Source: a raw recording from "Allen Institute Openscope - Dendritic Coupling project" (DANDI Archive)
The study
Awake, head-fixed mice free to run on a wheel watch Gabor sequences or natural movies, first habitual, later with pattern violations. Two depths of visual cortex are imaged together to ask whether coupling between apical dendrites and cell bodies depends on how well visual input matches prediction.

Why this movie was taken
It is a session with reversed playback. Female mouse 647715 (Rbp4-Cre;Camk2a-tTA;Ai93, 156 days), area PM; GCaMP6f in layer 5 pyramidal neurons, brighter when calcium rises. Left: nominal 24 µm, aimed at apical dendrites. Right: nominal 316 µm, aimed at cell bodies. Bright cells can ghost at the same spot in the other panel. Clip 0 to 50.11 s, 160 frames, each averaging 3 raw frames taken at 9.5 Hz (about 0.3 s), so faster changes are blurred. Motion-corrected and denoised by the authors; fixed contrast set separately per panel, gamma 0.7; scale not recorded. Movies: 'flower' forward then reversed 0.7-9.7 s, 'flower' reversed then forward 10.7-19.7 s, 'worms' reversed 20.7-29.7 and 30.7-39.7 s, 'worms' forward then reversed 40.7-49.7 s; blank screen between. Mean running speed near 0 cm/s, except about 3 at 20-25 s, 3 at 45-47.5 s and 15 from 47.5 s.

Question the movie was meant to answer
Which structures in each plane change brightness, when, and is there any relation between planes, to the movies or to running?

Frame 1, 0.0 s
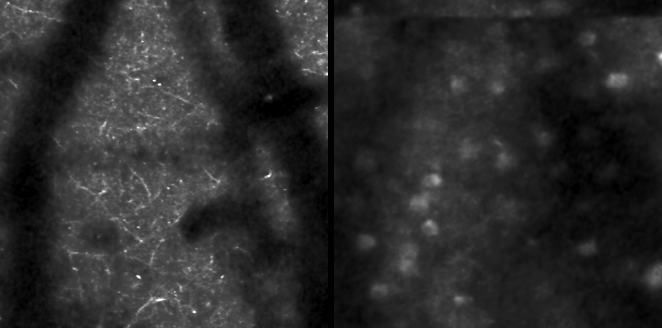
Layer 5 pyramidal neurons in visual area PM span the cortical depth. Their cell bodies and basal dendrites collect largely local and feedforward input, while a thick apical trunk ends in a tuft near the pia, where feedback from other areas arrives. In other work, tuft input can trigger calcium spikes that promote bursts, and backpropagating spikes can carry somatic activity upward, so the two compartments may act together or apart. The experiment asks whether that coupling shifts when familiar movies run backward and break the animal's prediction.

At 0.0 s the screen is blank and the mouse is still, so this is a pre-stimulus baseline. In the shallow plane, thin tuft branches and bright puncta, probably spines or branches cut in cross-section, fill the tissue between large surface vessels, whose blood carries no GCaMP6f and shades what lies below. In the deep plane about fifteen to twenty cell bodies stand out from diffuse neuropil; at least one has a brighter rim around a dimmer centre, as expected when GCaMP6f stays out of the nucleus. Those bright cells may be active or simply express more sensor; one frame cannot separate these. Nor can it show which tuft branch belongs to which soma.

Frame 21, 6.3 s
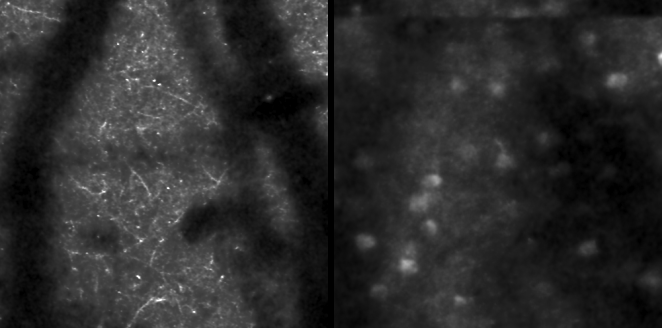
Individual layer 5 pyramidal neurons fire in brief, separate episodes while the "flower" movie plays, and the population does not respond as a whole. A dim, diffuse soma beside the chain brightens at 1.3 to 1.6 s. A chain soma flares at 3.2 s and is near rest by 4.1 s. A flanking soma rises at 5.0 s; it and the soma at the bottom of the chain, which had risen weakly around 2.2 s, peak together at 5.4 s and have mostly faded by 6.3 s. Loss of signal within about a second fits short spike bursts followed by calcium clearance, given GCaMP6f's fast decay. Neighbours that stay steadily bright probably just hold more sensor or resting calcium.

In the tuft plane, one branch beside a vessel dims by 0.3 s, before the movie starts. At 1.3 s two slanted segments on either side of a large vessel light up with the diffuse soma, as do other separate branches. Puncta brighten with the bursts at 3.2 and 5.4 s. None share the active somata's positions, so ghosting is unlikely, but matched timing alone does not link them. If the reversal falls midway, near 5.2 s, the paired flare straddles it, since one cell was already rising; it cannot be called a violation response. With the mouse still, running does not explain these events.

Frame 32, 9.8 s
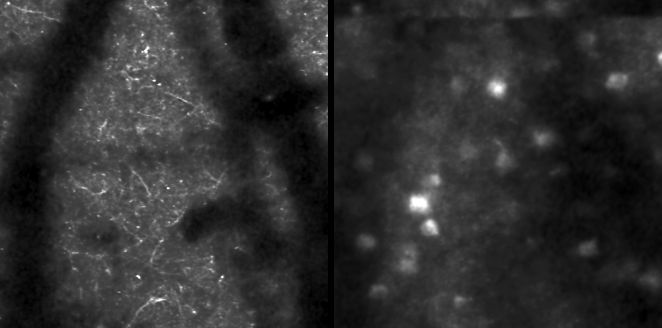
At least four layer 5 neurons now fire within a few tenths of a second around the movie's end, after about three seconds of relative quiet. Through 9.1 s most somata stay near rest, though one at the edge of the field brightens at 7.6 s and fades. An isolated upper soma then fires first, already at its peak at 9.5 s. By 9.8 s one chain soma has flared strongly too, and two others, the lower chain soma and a dim soma away from the chain, are rising. Neighbouring somata and the surrounding neuropil barely change, so this looks like a selective ensemble, probably spiking in bursts, rather than a whole-field artefact.

The movie stops at 9.7 s. The isolated soma fired before that, so its burst is not an offset response; one remains plausible for the two cells that are only now rising, though they could be following the last images or firing spontaneously. The end of the next movie will be a useful comparison. The mouse is still, so running is an unlikely driver.

In the tuft plane, a small group of branches and puncta between the vessels begins to brighten at 9.8 s. No flaring soma shares its position, which argues against ghosting. Backpropagating spikes or shared input could explain the match; which soma owns these branches remains unknown.

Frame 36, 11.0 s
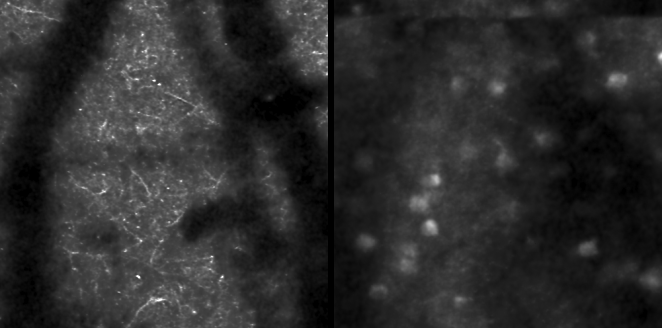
The ensemble's firing turns out to be staggered, and by 11.0 s it has died away. The isolated upper soma and the middle chain soma are already past their peak at 10.1 s, just when the lower chain soma and the dim soma away from the chain reach theirs. All four then decay towards rest, consistent with short bursts ending and calcium being cleared. The whole sequence spans about 0.6 s. The later pair starts within a few tenths of a second of the stop and keeps rising on the blank screen, which fits an offset response, though delayed responses to the last images or spontaneous firing remain possible.

In the tuft plane, the small branch group peaks at 10.1 s with that later pair, not with the earlier cells, so the later pair are the better candidates for its parent or for sharing its input. It has lost most of its signal by 10.4 s, while the lower chain soma is still elevated. Thin dendrites often clear calcium quickly, so this could be shared activity with faster decay, or a separate local event.

The reversed "flower" movie starts at 10.7 s, but no clear onset response appears by 11.0 s.

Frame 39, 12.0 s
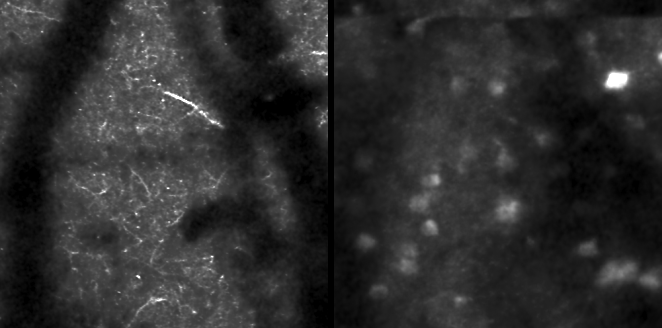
Layer 5 neurons fire in sequence during the first 1.3 s of the reversed "flower" movie. A soma at the field edge rises first, at 11.3 s, and is fading by 12.0 s. The large upper soma rises at 11.3 s, then jumps past the display ceiling by 11.7 s and stays there, probably a sustained burst. Next, its lower neighbours follow: one central soma and one beside the edge cell brighten mainly by 12.0 s. The clustered chain stays quiet, so the response is again selective.

In the tuft plane, a long branch beside the vessel lights up along its visible length between 11.3 and 11.7 s and is brightest at 12.0 s. Whole-branch calcium fits a dendritic spike or backpropagating spikes. Its start matches the big soma's jump, but its peak matches the soma beside the edge cell just as well, so neither can be named as its parent. It lies elsewhere from both, arguing against ghosting. A second branch near the far edge brightens by 12.0 s.

The mouse is still. One trial cannot separate an onset response, reversed content or chance.

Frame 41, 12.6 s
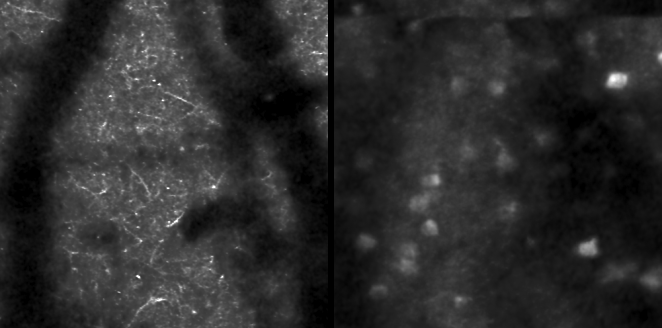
The first group of layer 5 neurons stops firing strongly while another cell takes over. The big upper soma falls below the display ceiling at 12.3 s and decays slowly, still bright at 12.6 s. Clipping hid its peak, so the earlier "sustained burst" is less secure: one burst with slow clearance would also fit. The central soma and the one beside the edge cell fade too, nearly to rest. A different soma, just above that pair, stays low until 12.3 s and flares by 12.6 s.

In the tuft plane, the long branch loses most of its signal by 12.3 s, well ahead of the big soma. As at 10.4 s, this fits faster calcium clearance in thin dendrites, though separate cells remain possible. The far-edge branch outlasts it, then dims by 12.6 s, just as a short branch beside the lower vessel brightens with the newly active soma. Their positions differ, arguing against ghosting; shared timing does not establish one cell.

The mouse remains still, so running is an unlikely cause.

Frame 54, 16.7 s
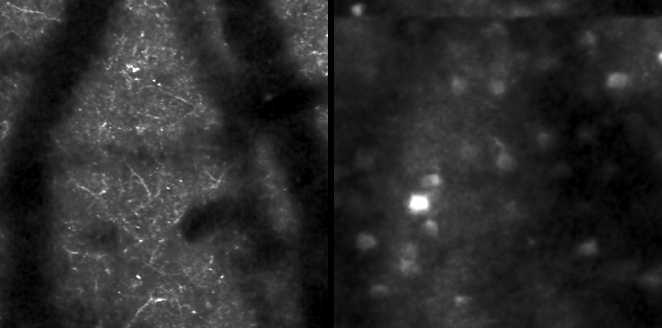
Layer 5 firing falls to a lull late in the reversed "flower", then resumes with a few separate cells. The isolated lower soma peaks at 12.9 s and its neighbour at the field edge at 13.2 s; both are dimming by 13.9 s, when a soma near the top rises weakly and briefly. A corner soma rises around 15.4 s and peaks near 15.8 s; it lies in a strip that motion correction may have displaced. One chain soma then passes the display ceiling by 16.7 s, probably a burst, while its neighbours stay low.

In the tuft plane, a short branch between the far vessels peaks at 12.9 s with the isolated soma. A tight cluster of upper puncta lights up with the chain soma at 16.7 s. The same puncta flared with the same soma at 3.2 s but barely rose with its burst at 9.8 s. A shared cell or input is therefore plausible, with some somatic bursts failing to fill the tuft. Their positions differ, arguing against ghosting.

If playback switches midway, near 15.2 s, the images around 16.7 s also appeared around 13.7 s, when this chain soma was quiet. Image content alone is therefore an unlikely cause; playback direction, recent history or spontaneous firing remain possible. The mouse is still.

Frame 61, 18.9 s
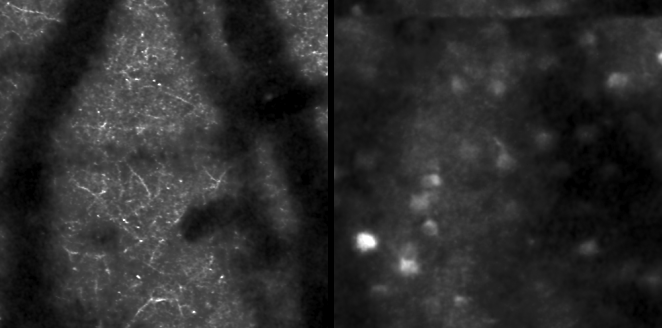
Two layer 5 neurons that fired together during the first movie fire together again, ending about a second of quiet. The chain soma that burst at 16.7 s drops below the display ceiling by 17.0 s and settles towards rest by about 18.3 s, and the corner soma fades too. The soma at the bottom of the chain and the flanking soma off to the side stay low through 18.6 s, then flare by 18.9 s, the flanking one past the ceiling. Their neighbours barely change. This is the pair that peaked at 5.4 s, so they may share input, though two coincidences are few. It is not the pair that rose at 10.1 s, which stays quiet here, so this firing says nothing about whether those cells respond to a movie's end.

In the tuft plane, the upper puncta lose most of their calcium by 17.0 s, ahead of the chain soma. Another small group between the vessels brightens by 18.3 s, before the pair fires, so backpropagation from this visible burst does not explain it; local input or unseen cells might. The mouse remains still.

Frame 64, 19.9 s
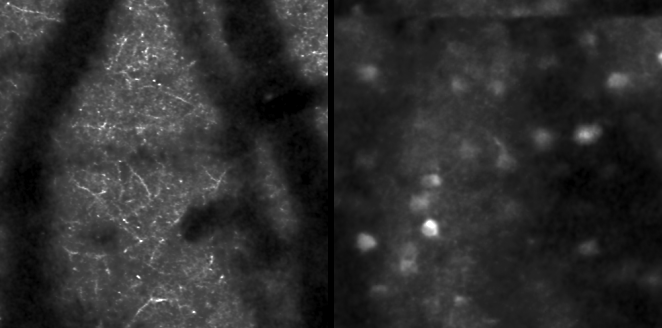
Layer 5 activity passes to new neurons as the second movie ends. The flanking pair declines steadily from 18.9 to 19.9 s, the bottom chain cell nearly to rest and the flanking cell still elevated, as expected when bursts stop and calcium clears. An isolated soma far from the chain begins rising by 19.2 s and is strongly bright by 19.5 s, while an upper soma rises more weakly.

Between 19.5 and 19.9 s the lower chain soma jumps sharply and the dim soma beside the isolated one rises modestly. These are the two cells that rose together around the first movie's stop. Both times they were near rest until the last images and climbed within a few tenths of a second of the blank screen, so an offset response gains support. Two stops are still few. The isolated cell started before the 19.7 s stop, so its firing is not an offset response.

In the tuft plane, upper branches and puncta brighten by 19.5 s with the isolated soma and partly fade by 19.9 s. No active soma shares their positions, so ghosting is unlikely, but shared timing cannot identify parent cells. The mouse remains still.

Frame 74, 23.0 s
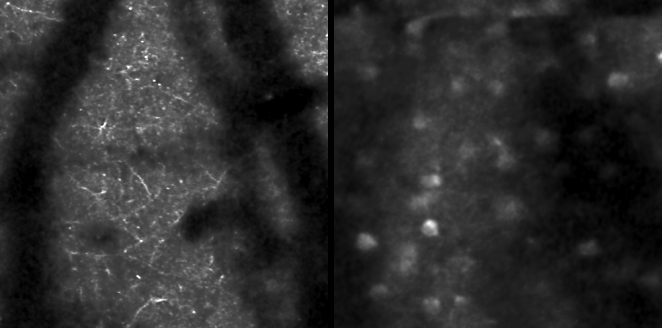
The pair of layer 5 neurons that follows movie stops peaks on the blank screen, and one of them keeps firing into the reversed "worms" movie. The lower chain soma passes the display ceiling at 20.2 s, when its dim partner also peaks. Part of the small tuft group that lit with them at 10.1 s brightens again at 20.2 s. Repetition of somata and branch together after both stops makes shared input, or one cell's soma and tuft, likelier than chance. The soma dips at 20.5 s and climbs again to 21.4 s; a single burst should fade sooner with GCaMP6f, so renewed spiking is likely. A lower soma flares at 21.4 s, 0.7 s after movie onset; one near the upper edge is brightest at 22.1 to 22.4 s.

In the tuft plane, a separate set of branches, including a fork beside the vessel and a curved lower branch, flares at 20.5 s and mostly fades by 21.4 s, alongside a soma in the unreliable edge strip. One neuron's tuft or shared input could explain this. It precedes the movie, so onset cannot be the cause; slow running from about 20 s might contribute. At 23.0 s a small branching segment brightens with a nearby but offset soma, so ghosting is unlikely, though common origin remains unproven.

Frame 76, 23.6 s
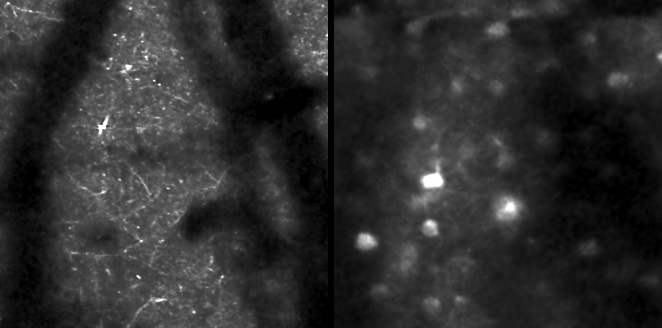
Two sites in the layer 5 plane fire strongly about 2.6 s into reversed "worms". The right part of one chain site, near rest at 23.0 s, passes the display ceiling at 23.3 s, with the adjoining part following by 23.6 s; this is probably two touching cells firing in succession, though one cell passing the display ceiling could look similar. A thin process leaving it brightens too, so calcium rises in the proximal dendrite as well as the soma. The isolated soma opposite jumps by 23.3 s and peaks at 23.6 s, the flanking soma also rises, and an upper-edge soma rises only by 23.6 s.

In the tuft plane, the branching segment saturates by 23.3 s and upper puncta join it. The segment's nearby soma brightens moderately, while the isolated soma and the chain site both jump in the same frame as the segment, so at least three cells are candidate partners and timing cannot choose between them. Backpropagating bursts or shared input fit, but the intervening trunk is unseen. Slow running may contribute. The same movie repeats at 30.7 s, so a stimulus-driven response should recur near 33.3 s.

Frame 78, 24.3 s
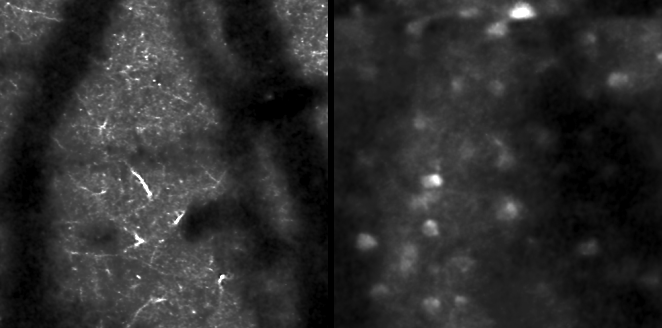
A different set of tuft branches takes over as the previous bursts end. In the tuft plane, the branching segment and upper puncta lose most of their signal by 24.0 s. Meanwhile four separated lower sites (a long branch, a segment beside the vessel, a small fork and a hooked tip) brighten together and strengthen by 24.3 s. A soma in the unreliable edge strip rises at 24.0 s and flares by 24.3 s. The branches and the edge-strip soma are not those of 20.5 s, all of which stay near rest now. This is a second cell's tuft filling with calcium, or a second group sharing input, rather than a repeat. No trunk is visible, so the link to the edge-strip soma remains a guess. No bright soma occupies the branches' positions, arguing against ghosting. Both events fall in the slow-running period.

In the layer 5 plane, the isolated soma declines while the chain site fades unevenly: its left part drops first, and the right part stays bright longer. This favours two touching cells without proving it. The upper-edge soma peaks at 24.0 s, just after the chain site. The branching segment again clears faster than the chain soma.

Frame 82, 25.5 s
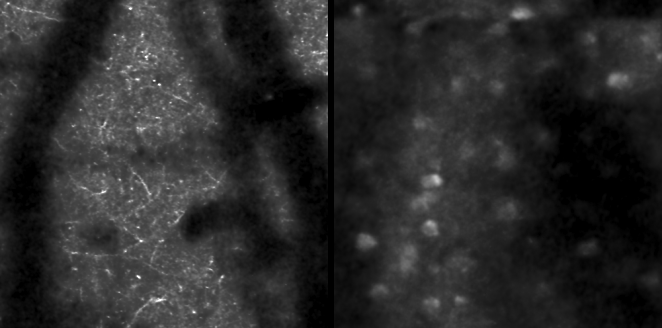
The tuft event ends and layer 5 goes quiet: no strong new burst appears over the next 1.2 s of reversed "worms". The four lower tuft sites that lit up together also lose calcium together, falling steeply by 24.6 s and nearly to rest by 24.9 s. Their shared fall, after a shared rise, supports one neuron's tuft or strongly common input over four unrelated local events. The soma in the edge strip stays very bright at 24.6 s and is still elevated at 25.5 s. This fits their proposed pairing, since thin dendrites have a high surface-to-volume ratio and can clear calcium faster than a soma, but it does not prove a connection.

The chain site and the isolated soma also decline smoothly, the latter to near rest, as expected once spiking stops. One soma near the far edge brightens modestly from 24.9 s. Slow running ends around 25 s, but the tuft signal had already fallen, so stopping did not end the event.

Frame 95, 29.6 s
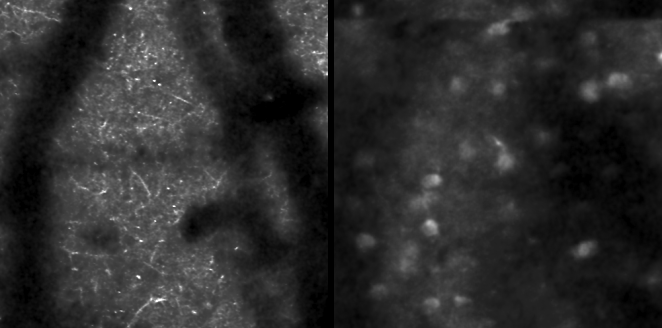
A pairing between tuft branches and a layer 5 soma returns here, then other somata fire with little tuft activity. At 26.2 s two slanted tuft segments on either side of a large vessel light up sharply, and both are dark by 26.8 s. The same two segments lit at 1.3 s. Both times a dim, diffuse soma beside the chain brightens with them, peaking about 0.3 s later. Their shared timing and slant suggest one dendrite passing beneath the vessel, and the repeat makes that soma, probably lying out of focus, a reasonable candidate parent. A second dim soma near the lower edge also rises at 26.5 s, so it is not the only one. A purely local dendritic spike is not required.

Somatic firing resumes late in reversed "worms". The lower chain soma rises by 28.4 s, peaks at 28.7 s and drops by 29.3 s; an upper-edge soma flares at 29.0 s. A central soma climbs more gradually with its attached process, so calcium rises in its proximal dendrite too. By 29.6 s two cells opposite the chain also brighten. All this starts before the movie stops, so an offset response is unlikely.

The mouse is still, so running is an unlikely driver. The 30.7 s repeat will test stimulus locking, with matching times near 36.2 and 39.0 s.

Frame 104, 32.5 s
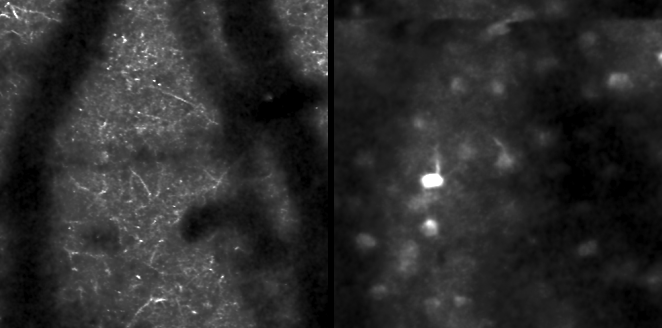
One chain neuron now bursts strongly, 1.8 s into the repeat of reversed "worms". Its right side begins to brighten by 32.1 s, and by 32.5 s the whole soma exceeds the display ceiling, with calcium high in the proximal dendrite. This appears to be the site that fired at 23.3 s, but about 0.8 s earlier relative to movie onset. Loose stimulus drive is possible; tight locking to one image is not supported.

Earlier, the central soma and its process peak together at 30.3 s on the blank screen, and an upper-edge soma peaks just after. Both were already active before the movie stopped, so this is not a pure offset response. At 31.5 s the central site rises again with its process silent, so an overlapping second cell is likelier than a weaker burst of the first.

In the tuft plane, upper puncta flare at 30.3 s exactly with the central soma and its process, and vanish by 30.6 s. A curved branch in the far corner lights at 31.5 s with the second, process-free rise. A different branch in that corner lights at 32.5 s with the chain burst and its proximal dendrite. Each somatic event thus has its own tuft match; shared input or backpropagation could explain them, but no trunk is visible. The mouse is still.

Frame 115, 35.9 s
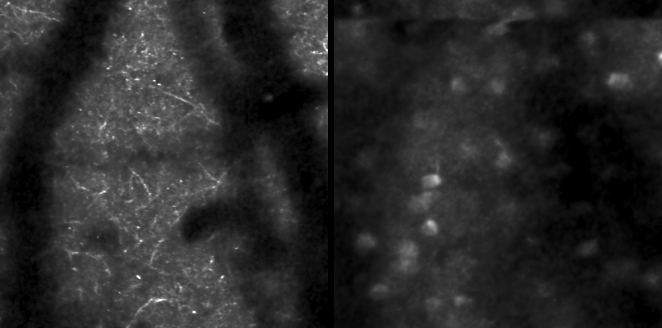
The chain neuron probably fires a second burst before going quiet. Its soma stays above the display ceiling through 33.7 s, hiding any change, but its attached process dims at 33.1 s and brightens again by 33.4 to 33.7 s. Calcium then falls, the left part of the soma again fading before the right. This site was also active about 2.6 s into the first showing, so loose stimulus drive gains support, but the four lower tuft sites that fired together at 24.3 s are quiet at the matching time.

In the tuft plane, the corner branch that lit with this burst dims and recovers with the process, strengthening the case for one neuron or shared input. The long branch of 11.7 to 12.0 s flares again at 33.7 s, and the soma beside the edge cell brightens with it, as at 12.0 s. The large upper soma stays silent, so the earlier match with that cell was probably chance and the fainter soma is the better partner. A lower chain soma saturates at 33.4 s together with two other tuft sites.

Another chain soma peaks near 35.3 s alongside an edge tuft branch. The mouse is still.

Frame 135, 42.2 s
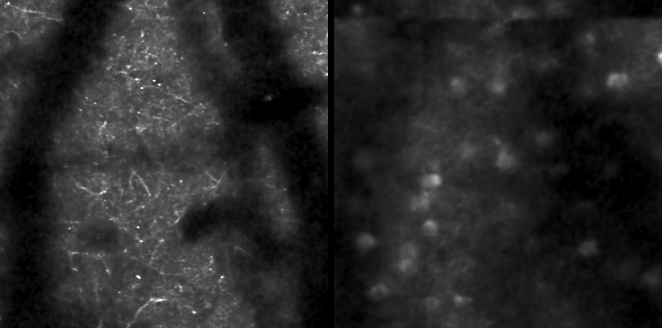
Layer 5 firing fades into the longest quiet spell so far, after a last few brief events late in the second showing of reversed "worms". The chain somata decline from 35.9 s and stay near rest from about 38.1 s, as expected once spiking stops and calcium clears. A corner soma flares at 36.6 to 36.9 s, a lower soma at 37.5 s and the upper-edge soma at 38.4 to 38.8 s. Then almost nothing fires from about 39 s.

In the tuft plane, two neighbouring puncta saturate and a short segment across the vessel brightens at 36.9 s. At 37.5 to 37.8 s a thick lower branch, a slanted segment by the fork and a far-corner branch light together and are nearly gone by 38.1 s. One neuron's tuft filling with calcium, or shared input, could explain that set; the lower soma fires with it. The mouse is still, so a multi-branch event does not need running.

The upper-edge soma, which flared 8.3 s into the first showing, fires about 7.7 s into this one, so loose movie drive is possible. The lower chain soma and the two slanted tuft segments do not repeat at their matching times, so their firing was not reliably image-locked. Neither the stop nor the new onset evokes a clear response.

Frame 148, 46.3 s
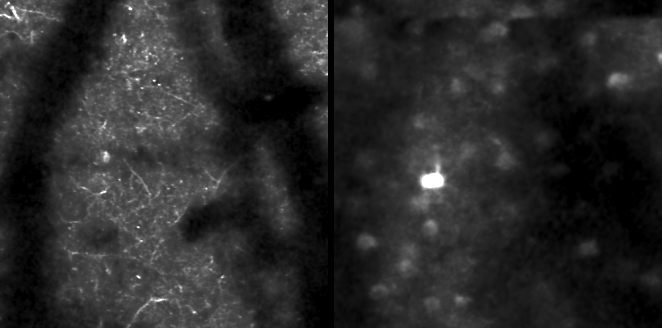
A few layer 5 neurons burst briefly during forward "worms", then the chain site fires strongly soon after the probable reversal. The flanking soma brightens at 43.2 s, the central site at 43.5 s and a diffuse upper soma at 43.8 s; the central one is near rest by 44.1 s, the upper one by about 45 s. A curved corner tuft branch flares at 43.5 s and is gone by 44.1 s. The same branch lit at 31.5 s, again with the central site bright and its process silent. One neuron, distinct from the process-bearing cell, may supply both.

The chain site stays at rest through 45.7 s, then passes the display ceiling by 46.3 s with its attached process, so its proximal dendrite fills with calcium. If playback turns near 45.2 s, similar images at 44.1 s left it quiet, so image content alone is unlikely. Reversal and slow running begin together here, so neither can be credited; earlier bursts came both with and without running.

In the tuft plane, the other corner branch, upper puncta and a compact spot brighten too, the same sites that lit with this cell at 32.5 and 33.4 s, so common origin or strong shared input gains support. The spot overlies the process's tip, so it might be this cell's ascending dendrite. Ghosting is less likely, since the brighter soma leaves no matching ghost.

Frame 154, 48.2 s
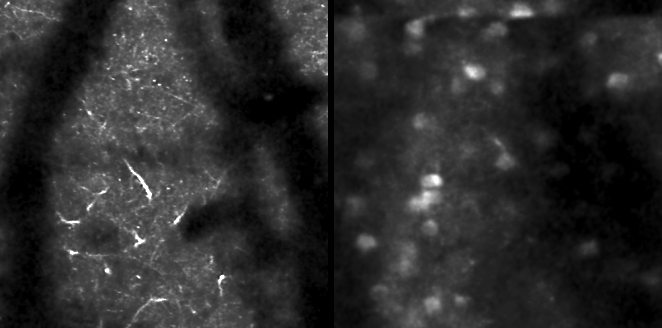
Layer 5 firing passes from cell to cell, then several sets of tuft branches light up as the mouse runs faster. The chain site begins to fall below the display ceiling at 47.0 s and shows two thin processes, one at each end, which supports two touching cells. The soma just below it peaks then, and the upper-edge soma too. At 47.3 s the central soma and its proximal dendrite brighten together, and the upper puncta that matched them at 30.3 s flare again, a second coincidence favouring one neuron. The vessel-side fork and curved lower branch are strongest slightly later, at 47.6 s; they are the set seen at 20.5 s, and the same edge-strip soma rises weakly, so they probably belong to another cell.

By 48.2 s the long branch, vessel-side segment, small fork and hooked tip of 24.3 s flare together, and the edge-strip soma that accompanied them then rises again, so one neuron's tuft becomes likelier. Another set, silent at 24.3 s, starts earlier, at 47.9 s, together with an upper soma that was also silent then and peaks at 48.2 s. That soma and those branches form a separate candidate pair. Both 24.3 s and now involve running, so locomotion or arousal may help, but so few coincidences cannot establish it.

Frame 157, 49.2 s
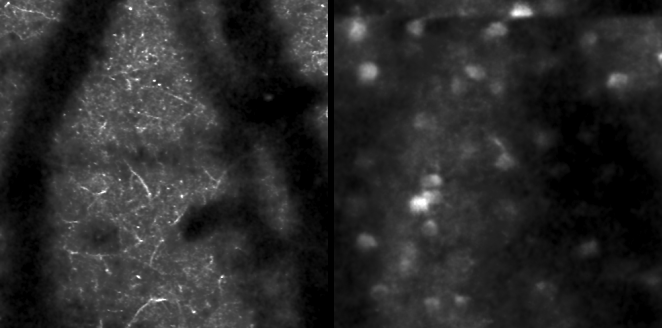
The tuft events end while layer 5 firing moves on to other neurons. The long branch, vessel-side segment and fork stay bright through 48.5 s, then fall together by 48.8 s and approach rest by 49.2 s, again behaving like one neuron's tuft or strongly shared input. The edge-strip soma brightens further at 48.5 s and stays high after the branches fade, as at 24.6 s. The second set is already dimming at 48.5 s, in step with the upper soma, which supports two cells with overlapping tufts. A third pair of sites flares only at 48.5 s, with a dim soma near the lower edge.

In the layer 5 plane, the middle chain soma passes the display ceiling at 48.5 s and declines by 49.2 s. The upper puncta that lit with it at 3.2 and 16.7 s light again at 48.5 s, a third coincidence that makes a shared cell or input likely. Its touching neighbour changes little, so these are probably two cells. A soma near the field edge flares by 48.8 s and another above it by 49.2 s. All this precedes the 49.7 s stop, so it is not an offset response; fast running may contribute.

